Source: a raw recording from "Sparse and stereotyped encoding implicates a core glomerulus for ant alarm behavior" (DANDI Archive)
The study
The authors image odour-evoked calcium in the antennal lobe, the brain's first smell centre, of living clonal raider ants (Ooceraea biroi), asking how alarm pheromones are represented across glomeruli and how alike this is between individuals.

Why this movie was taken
It is one of many recordings, each giving one ant an alarm pheromone, a general odorant or paraffin oil (control). Here a worker 97-104 days into adulthood gets the alarm pheromone 4-methyl-3-heptanol (48%) from 2.3 to 7.3 s. Olfactory sensory neurons express GCaMP6s (ObirOrco-QF2, 15xQUAS-GCaMP6s); their axons end in glomeruli, which brighten as calcium rises. Right antennal lobe, up lateral, right anterior (picture possibly rotated or mirrored). Left panel: fluorescence, dim planes brightened, fixed contrast. Right panel: rise over the first two volumes, black 0% or less to white +283%; falls are not shown. Each frame is a maximum projection of 8 of 33 two-photon planes (35-140 µm deep, 15 µm apart), so depths overlap. 40 volumes, about 1.2 s apart, 0-47.18 s; 0.385 µm per pixel. Sideways shifts were corrected, but not depth drift or bleaching; movement can cause speckle, patches or bright edges at right.

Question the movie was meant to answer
Does fluorescence in the antennal lobe change around the odour, and if so where, when and for how long?

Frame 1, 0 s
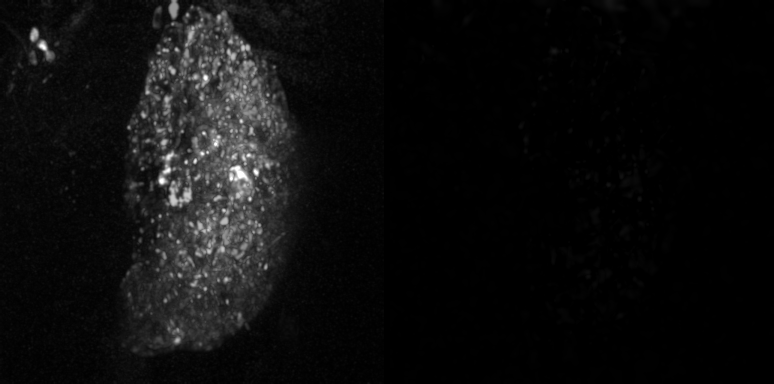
The antennal lobe is at rest, waiting for odour. Olfactory sensory neurons in the antenna send their axons here, and in insects generally those carrying the same receptor converge on one glomerulus, where they contact projection neurons and local interneurons. Clonal raider ants have about 500 glomeruli, reflecting an expanded odorant receptor family. Because GCaMP6s is driven through Orco, the co-receptor these receptors need, the signal reports calcium in sensory axons, the lobe's input rather than its output.

The axon terminals fill an elongated lobe, its long axis running lateral to medial, packed with granular, overlapping neuropil. A few patches midway along it are brightest, but resting brightness mixes reporter level, axon density and baseline calcium, so it does not mark them as pheromone-responsive. The bright ovals outside the lateral end resemble labelled cell bodies, though their identity is uncertain.

Fluorescence change is almost nil, with only faint flecks; as this volume is part of the baseline, that is expected, and it shows little fluctuation between the first two volumes. From 2.3 s, 4-methyl-3-heptanol will test whether an alarm signal recruits a few glomeruli or many, and for how long.

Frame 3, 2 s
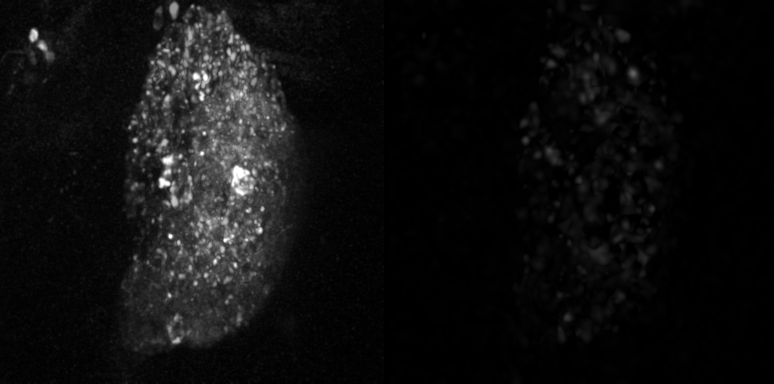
The antennal lobe shows no clear odour response yet; the tissue itself has probably shifted in depth. The first second stayed quiet, then in this volume, at about the time the odour valve opens, faint rises appear scattered from the lateral to the medial end, with no single glomerulus dominating.

Sensory axon calcium alone would brighten terminals in place. Instead, the labelled structures are partly exchanged: a cluster in the lateral third and a small ring near the medial end emerge, the anterior mid-lobe patch becomes rounder and brighter, and the posterior U-shaped patch beside it and a ring of terminals just lateral to it fade. Simultaneous gains and losses across unrelated glomeruli fit the brain moving so that neighbouring neuropil enters the imaged planes. Pheromone is not needed to explain it: a similar step occurs at this volume in other recordings from this ant and, more mildly, in another ant given only paraffin oil. A change in airflow at the valve, settling at the start of a recording, or movement by the ant could each cause it.

An early pheromone contribution, for instance in the anterior patch, cannot be excluded. A true response should persist and grow in the same glomeruli through the pulse.

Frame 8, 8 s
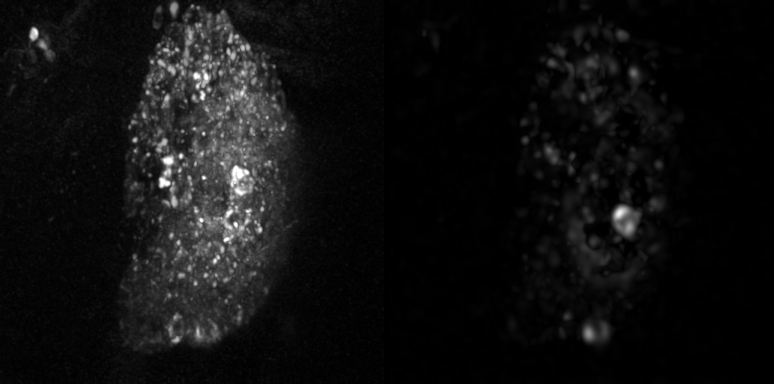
The pheromone now appears to be driving sensory axons into two well-separated glomeruli. One, next to the bright anterior mid-lobe patch on its medial side, and another at the medial edge beside the small ring, both show a first faint rise at about 7 s. By 8 s the mid-lobe one has jumped to a strong, compact rise averaging about 140% over baseline, and the medial-edge one is clear but weaker. A small spot just anterior to the mid-lobe glomerulus brightens with them, to about 50%, so it may be a weak third responder. All gain fluorescence in place while most neighbours change far less, as expected if axons sharing a tuned receptor fire and calcium enters their terminals. Depth motion remains a less likely alternative until the rises prove to last.

They appear around nominal odour offset, about 5 s after onset. Olfactory neurons usually respond far faster, so slow odour arrival is the likely cause. An off-response is less likely: when this ant received the related ketone in another recording, the same mid-lobe glomerulus was already rising at 6 s, before the valve closed.

The weak flecks and the posterior-medial crescent come and go between volumes, supporting tissue movement. The anterior patch I had held open as an early response has not grown, which weakens that idea.

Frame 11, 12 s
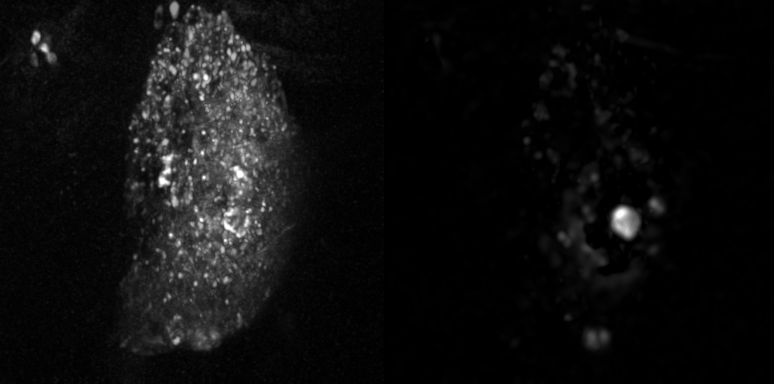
The sensory axons in the mid-lobe glomerulus are still loaded with calcium at 12 s, nearly 5 s after nominal odour offset. Their rise kept growing until 11 s, from about 140% to more than 190% over baseline, and at 12 s fills the glomerulus more evenly. GCaMP6s decays over a second or two, so indicator lag alone cannot explain a signal that grows after the valve closes; lingering pheromone or continued firing is more probable, though this movie cannot separate them.

The brain has probably shifted back toward its starting depth in this last volume. The flecks across the lateral half mostly vanish together, while the anterior mid-lobe patch and medial ring, which emerged at 2 s, fade. The mid-lobe glomerulus keeps its strong rise through that shift, making motion a poor explanation for it.

The medial-edge glomerulus also grew until 11 s, then weakened into two lobes. Because this coincides with the shift, falling calcium and loss of focus are both possible. The small spot just anterior to the strong glomerulus has brightened steadily and persists through the shift, so it is probably a weaker responder.

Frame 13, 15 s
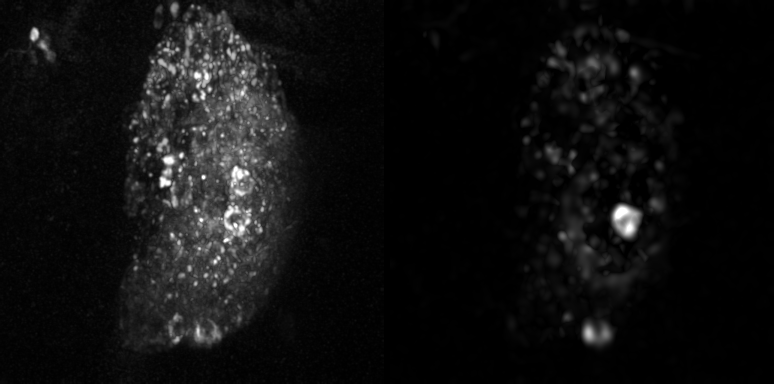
Sensory axons of the mid-lobe glomerulus still hold high calcium at 15 s, more than 7 s after nominal odour offset. Their rise is somewhat stronger than at 12 s, averaging about 200% over baseline, with no sign of decay. Part of that gain may come from a change of plane. Lingering pheromone or sustained firing remains the probable cause, and the outlasting of indicator decay is now clearer. The glomerulus looks more like a rim around a dimmer core, perhaps because axon terminals are denser at its edge, or because a different depth is being sampled.

The brain has probably moved again: flecks return across the lateral half over two volumes, as the rounded anterior patch and medial ring re-emerge. The medial-edge glomerulus strengthens along with them, so its dip at 12 s was probably mostly loss of focus rather than falling calcium; renewed input is possible but less likely. The small spot anterior to the strong glomerulus dims only slightly during the same shift, staying about as bright as at 11 s, so it remains a probable weak responder.

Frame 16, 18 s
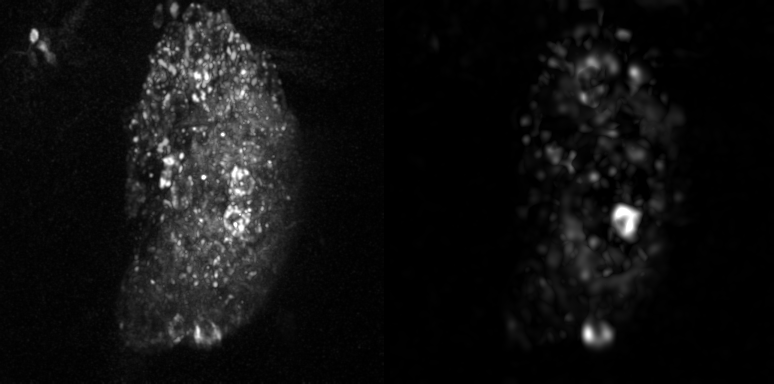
The sensory axons of both responding glomeruli are still holding high calcium more than 10 s after nominal odour offset. The mid-lobe rise stays in place through every volume and is, if anything, slightly stronger by 18 s, and its dimmer core persists. The medial-edge glomerulus also holds, or gains a little, so its dip at 12 s now looks even more like loss of focus. A plateau this long probably reflects pheromone lingering around the antenna or its receptors, or continued firing, although drift in depth could inflate its height.

The brain is probably still shifting. At 16 s the diffuse posterior-medial rise drops out while the labelled cells outside the lobe brighten for that one volume, and both reverse at 17 s. By 18 s flecks and weak haze strengthen across much of the lobe, including a spot near the lateral end. Late, weak recruitment of more glomeruli is possible, but simultaneous gains in so many places fit movement better.

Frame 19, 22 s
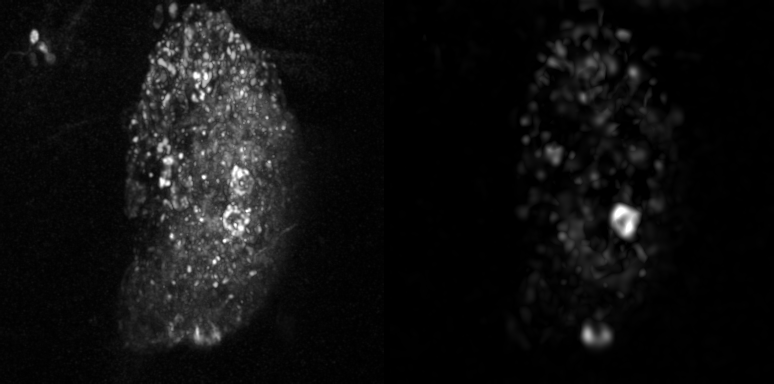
The sensory axons of the mid-lobe glomerulus still carry high calcium about 15 s after nominal odour offset. Their rise is nearly flat through 21 s and at most slightly weaker at 22 s, with the bright rim and dimmer core unchanged. At most, recovery is just beginning. Lingering pheromone or continued firing remains the likely cause.

The brain has probably shifted part of the way back toward its starting depth in the last volume. The lateral ring of flecks, the spot beside it and the haze over the anterior flank, which was strongest near 19 s, mostly weaken by 22 s, while the medial ring and anterior patch also fade in the tissue itself. This repeats the 12 s pattern and makes late recruitment of more glomeruli less likely.

The medial-edge glomerulus dims modestly and looks more two-lobed in that same volume, as it did at 12 s, so loss of focus explains this at least as well as falling calcium.

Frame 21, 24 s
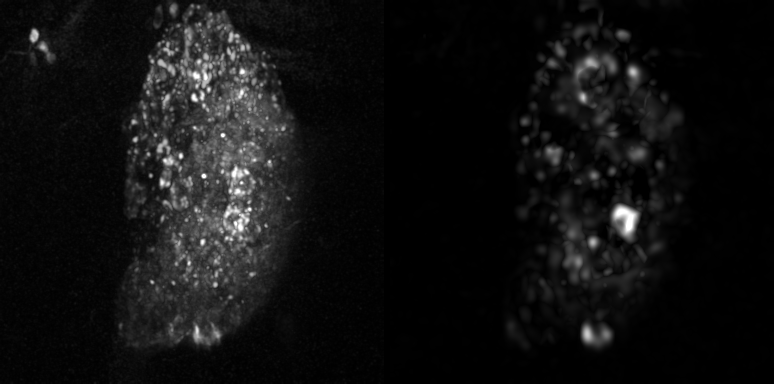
The sensory axons of the mid-lobe glomerulus still hold high calcium about 17 s after nominal odour offset. Their rise is nearly as strong at 24 s as at 22 s, and the slight weakening I noted then has not reversed. The brightest part of the rim lies at the top of the display range, so a small fall there would be hidden; recovery may be just beginning. Pheromone lingering near the receptors, or continued firing, remains probable.

The brain has probably moved in depth yet again. Over two volumes the lateral ring, the spot anterior to it, the anterior haze and a posterior-medial patch strengthen together, and a small spot posterior and medial to the strong glomerulus brightens. In the tissue itself, the responding glomerulus loses its clean ring of terminals and looks more granular, as if cut at another level. Late recruitment cannot be excluded, but the spread favours movement.

The medial-edge glomerulus stays two-lobed and nearly steady. It does not rebound with the flecks as it did at 15 s, and its anterior lobe stays about a quarter below its 18 s level, so a small real fall in calcium is now somewhat more plausible, unless this shift reaches a different depth.

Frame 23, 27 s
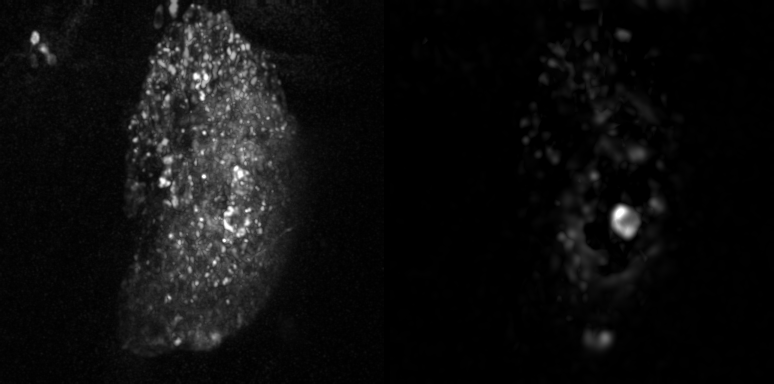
The sensory axons of the mid-lobe glomerulus are still loaded with calcium almost 20 s after nominal odour offset, and this is a relatively trustworthy reading because the brain has probably moved back toward its starting depth. From 24 to 25 s the surrounding flecks hardly change while the mid-lobe rise slips a little, a first hint of clearance. Then, within one volume, the lateral ring, the spots beside it and the anterior haze nearly vanish together. In the tissue itself, the granular mid-lobe terminals regain a C-shaped outline. Late recruitment of those other glomeruli is therefore unlikely.

The strong rise survives as a rounder rim and grey core, slightly less intense than before. Calcium is probably starting to fall, although the change in plane could contribute to this last step. The two lobes of the medial-edge glomerulus now part company. The posterior lobe loses most of its rise at once, as loss of focus predicts, while the anterior lobe slips only a little and stands at about half its 18 s level after a gradual fall, which suggests real clearance there.

The small spot anterior to the strong glomerulus shows more clearly again, as at 12 s but dimmer: a weak responder best seen near this depth. The posterior-medial spot disappears, as movement predicts.

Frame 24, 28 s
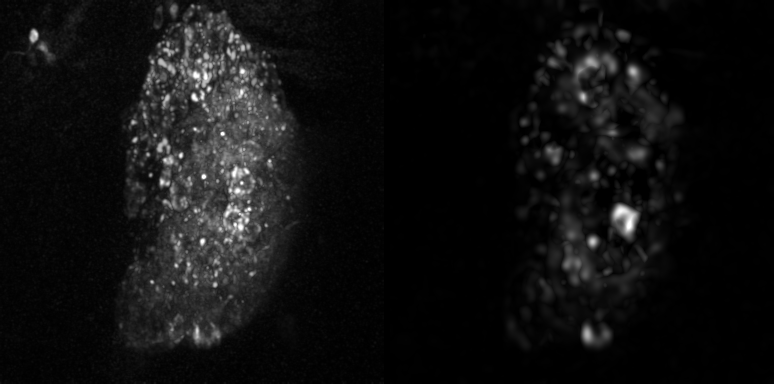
The sensory axons of the mid-lobe glomerulus keep high calcium about 21 s after nominal odour offset, while the brain has probably jumped back in depth within a single volume. The lateral ring, the spots around it and the anterior haze all return together, the spot posterior and medial to the strong glomerulus reappears, and the anterior patch becomes rounder in the tissue itself. Such a joint reversal fits movement far better than fresh recruitment of many receptor types.

The planes now match those at 25 s, which allows a fair comparison. The mid-lobe rise is angular again and close to its 25 s strength, but slightly weaker, including along its rim. The small losses at 25 and 27 s therefore probably include slow calcium clearance as well as the change of plane.

The medial-edge glomerulus brightens into a cup as the labelled structure there sharpens, but only its posterior lobe recovers. The anterior lobe stays near half its 18 s level. Returning focus explains the first, and a real, gradual fall in calcium best explains the second. The faint spot anterior to the strong glomerulus dims again, as expected if it is seen best near the starting depth.

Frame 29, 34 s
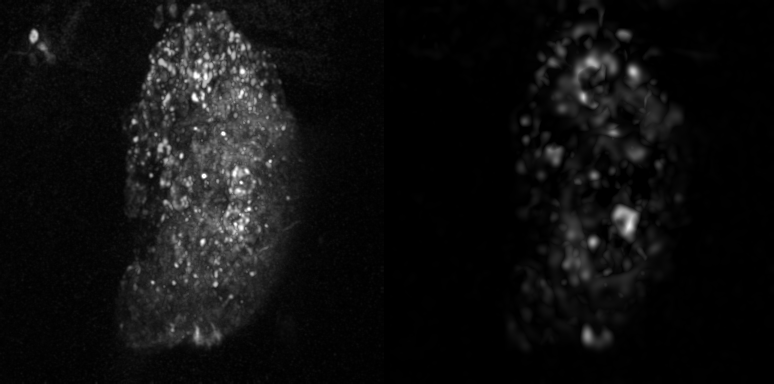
The sensory axons of the mid-lobe glomerulus are now clearing calcium, slowly, about 27 s after nominal odour offset. Their rise remains the strongest in the lobe, but it drops by about a third from 28 to 34 s, from roughly 180% to 120% over baseline. The lateral ring and its neighbouring spots make a useful depth check: they dip modestly at 33 s, then at 34 s are at least as strong as at 28 s, so the two ends sample similar planes. Against that match the mid-lobe decline is real fluorescence loss rather than another shift, and bleaching alone would have dimmed the ring as well.

The medial-edge glomerulus also weakens, its cup separating into two lobes again, this time without the lateral ring vanishing. Both lobes lose strength, the anterior one by about a third, so calcium is probably falling there too.

Such gradual decline would fit pheromone slowly leaving the receptors or firing tapering off. The spot posterior and medial to the strong glomerulus fades around 30 s and partly returns, so small movements probably continue.

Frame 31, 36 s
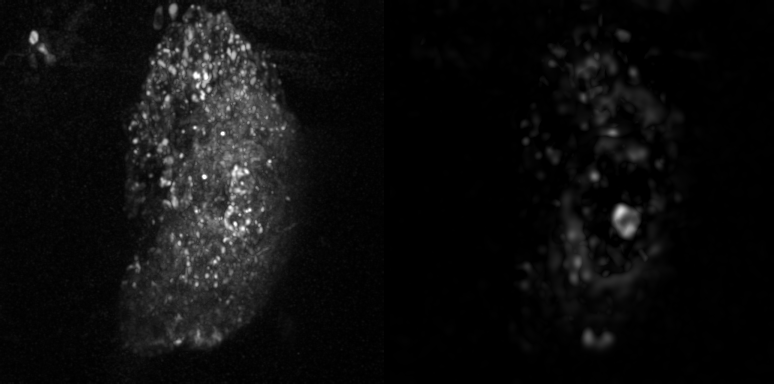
The sensory axons of the mid-lobe glomerulus still hold a strong calcium rise almost 29 s after nominal odour offset, but it is slowly emptying. The rise slips a little further from 34 to 35 s. At 36 s it becomes a rounder rim around a grey core, as at 27 s, and brightens slightly because the plane has probably changed again. Set against 27 s, when the brain lay at a similar depth, the rise is more than a quarter weaker, which supports the gradual decline seen by 34 s.

The brain appears to have moved back toward its starting depth within that single volume. The lateral ring, the bright spot beside it, the patch on the posterior flank and the spot posterior and medial to the strong glomerulus collapse together, while the mid-lobe terminals regain their C-shaped outline in the tissue. Those weaker rises therefore still look like movement, whereas the mid-lobe response survives it.

The medial-edge glomerulus dims into two separate lobes. Most of this step is in the posterior lobe and is probably lost focus; the anterior lobe is about half as strong as at 27 s, continuing its slow fall. The weak responder anterior to the strong glomerulus returns only faintly, at about half its 27 s rise, as expected if its calcium is falling as well.

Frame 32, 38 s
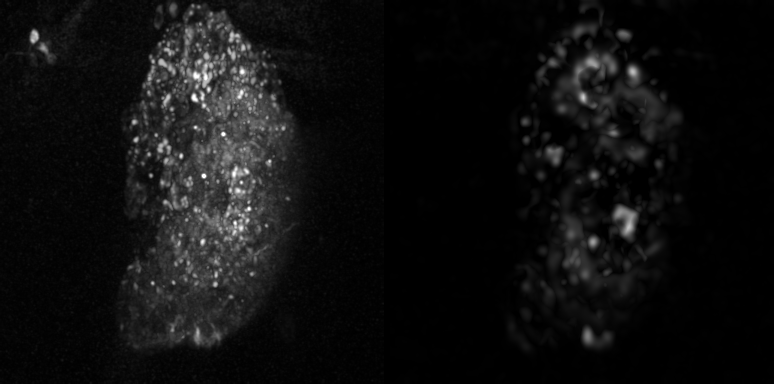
The sensory axons of the mid-lobe glomerulus still carry a clear calcium rise about 30 s after nominal odour offset, though it continues to weaken and the brain has probably jumped away from its starting depth again, within one volume. The lateral ring, its neighbouring spots, a patch on the posterior flank and the spot posterior and medial to the strong glomerulus all return together, while the C-shaped mid-lobe terminals break into granules in the tissue itself. Sudden firing by so many receptor types this late is unlikely.

The mid-lobe rise turns from a round rim into an angular one, open posteriorly and dimmer. The planes now resemble those at 28 and 34 s, with the lateral ring nearly as bright, yet the rise has fallen from about 180% to 120% and now 100% over baseline. This is good evidence for slow clearance; bleaching can account for only a small part of it.

The medial-edge glomerulus regains a partial cup because its posterior lobe brightens. This again fits returning focus better than renewed input, since the anterior lobe does not recover and is only half as strong as at 28 s.

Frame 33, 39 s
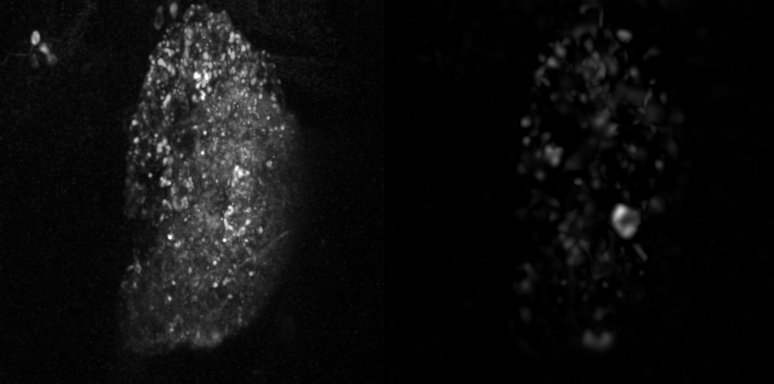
The sensory axons of the mid-lobe glomerulus still hold raised calcium about 32 s after nominal odour offset. Their rise closes from an angular, open shape into a full rim around a grey core and brightens somewhat, because the plane has probably changed. Compared with other moments near this depth it continues downward: about 180% over baseline at 27 s, 130% at 36 s and 120% now. Slow clearance therefore still holds, with the volume-to-volume jumps laid on top of it.

The brain has probably returned toward its starting depth within this one volume. The lateral ring, the bright spot anterior to it, the anterior haze and the spot posterior and medial to the strong glomerulus all collapse, while the mid-lobe terminals regain their C-shaped outline in the tissue.

The patch on the posterior flank stays nearly as strong this time, although it collapsed with the others at 12, 27 and 36 s. It was also present at 2 s, before any response, so it is probably displaced tissue that needs a particular combination of shifts, rather than a late responder.

The medial-edge glomerulus dims again, almost entirely in its posterior lobe, and loss of focus is the likelier cause of this step.

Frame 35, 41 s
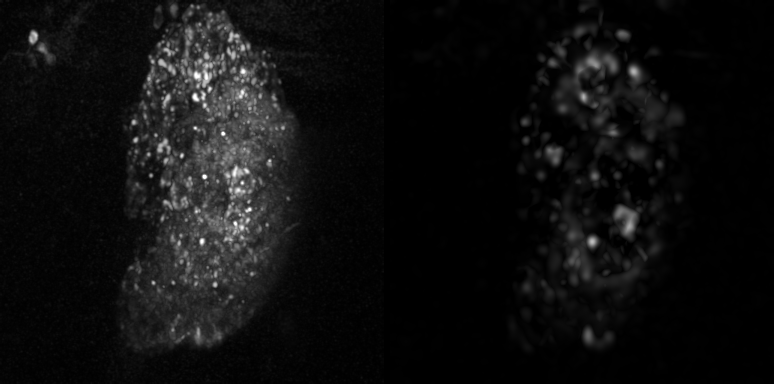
The sensory axons of the mid-lobe glomerulus still hold raised calcium about 34 s after nominal odour offset, but their rise dims over two volumes and its full rim becomes angular. The brain has probably moved away from its starting depth again, this time more gradually. The lateral ring, the spot anterior to it and the spot posterior and medial to the strong glomerulus appear partly at 40 s and strengthen by 41 s, while the C-shaped mid-lobe terminals break into granules in the tissue itself.

Part of the dimming follows that shift. Yet the planes now resemble those at 38 s, and the rise is about a fifth weaker than it was then and less than half its 28 s strength, so slow calcium clearance is continuing underneath the movement.

The medial-edge glomerulus regains a cup with a brighter posterior lobe, as at 28 and 38 s, favouring returning focus over renewed input. Its anterior lobe keeps fading.

The patch on the posterior flank changes little. It does not track every shift, so slow local displacement remains its likeliest cause.

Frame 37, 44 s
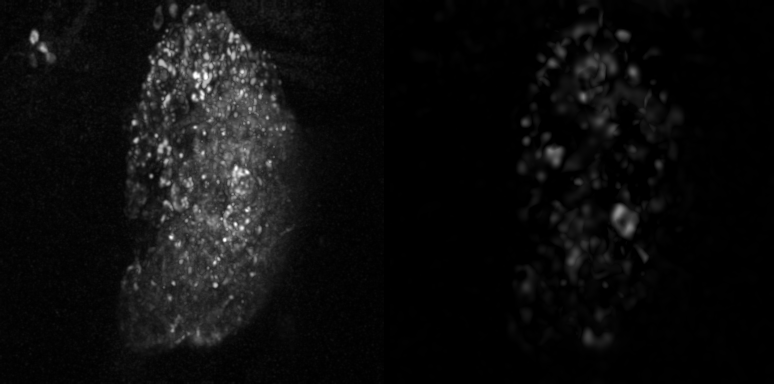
The sensory axons of the mid-lobe glomerulus still hold raised calcium about 36 s after nominal odour offset. Their rise is nearly unchanged from 41 to 42 s, then closes by 44 s into a fuller rim around a grey core and brightens slightly. That small gain probably comes from the plane, because the rise is still clearly weaker than at 36 or 39 s, when the brain lay closer to its starting depth. Slow clearance fits the longer trend, although this partial return is not a perfect depth match.

The brain has probably moved part of the way back toward its starting depth within that last volume. The spot posterior and medial to the strong glomerulus vanishes, along with several isolated bright puncta in the tissue itself, while the lateral ring, its neighbouring spots and the anterior haze weaken without fully disappearing.

The medial-edge glomerulus dims modestly, its posterior lobe most, again more like lost focus than falling calcium in this one step. The patch on the posterior flank persists almost unchanged through another shift, which still fits slow local displacement best.

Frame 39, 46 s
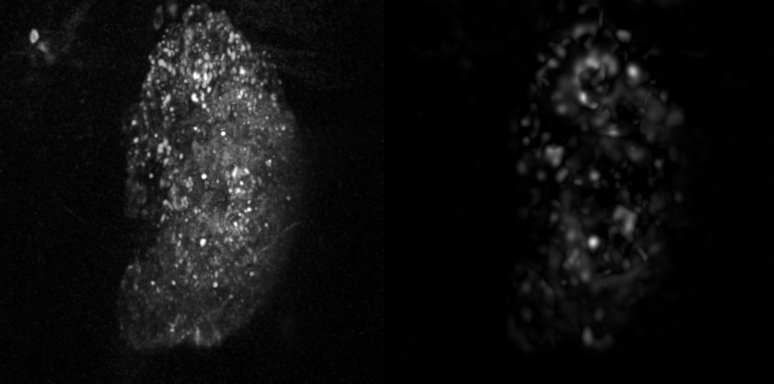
The sensory axons of the mid-lobe glomerulus still hold some raised calcium almost 39 s after nominal odour offset, but their rise dims over two volumes and its full rim becomes angular and open posteriorly. The brain has probably moved away from its starting depth again: isolated puncta reappear in the tissue itself, two of the labelled cells outside the lobe fade, and the lateral ring, its neighbouring spots and the anterior haze strengthen by 45 s. The spot posterior and medial to the strong glomerulus returns too, and by 46 s outshines it. Because it matches a compact punctum and has followed these jumps repeatedly, new firing there is unlikely.

The shift explains part of the mid-lobe dimming, but not most of the longer fall. With the lateral ring near its 28 s brightness, the mid-lobe rise is only about a third of what it was then, so its calcium has fallen substantially. With the recording nearly over, this glomerulus has not quite returned to baseline.

The medial-edge glomerulus keeps a weak cup, brighter posteriorly, while its anterior lobe is close to baseline. The posterior-flank patch persists through this shift, probably as displaced tissue.

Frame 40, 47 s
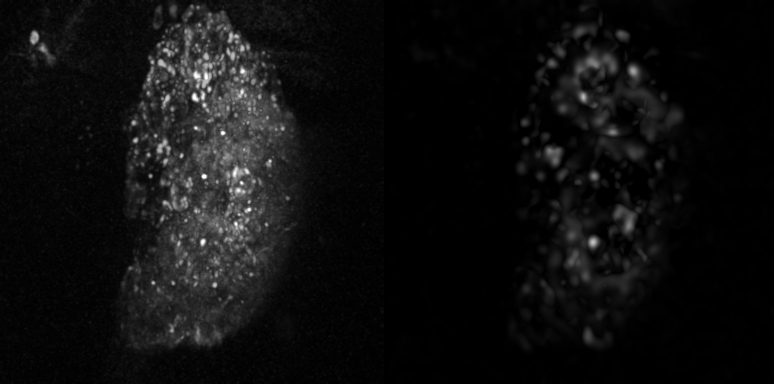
The sensory axons of the mid-lobe glomerulus end the recording with calcium still slightly raised, about 40 s after nominal odour offset. Their angular rise is nearly unchanged from 46 s, and the medial-edge glomerulus keeps its weak cup. The brain seems to have stayed near the same depth: the lateral ring and its neighbouring spots weaken only slightly, and the anterior haze spreads a little, so this last step alone adds nothing on clearance.

Overall, the best-supported pheromone response is this one glomerulus, rising at 7-8 s, peaking near 18-19 s at more than 200% over baseline, falling to half by about 35-38 s and ending near a quarter of its peak. The medial-edge glomerulus is a weaker partner that decays in parallel, with a faint third responder just anterior to the strong one. Such sparse input matches earlier work in this species, where only a handful of about 500 glomeruli respond to alarm pheromone (PMC11265976), although only part of the lobe's depth is shown. The posterior-flank patch and other weak rises are probably displaced tissue. Lingering pheromone or sustained firing remain the likeliest causes of the long response, and without a paraffin oil trial from this ant, odour specificity is not fully tested.

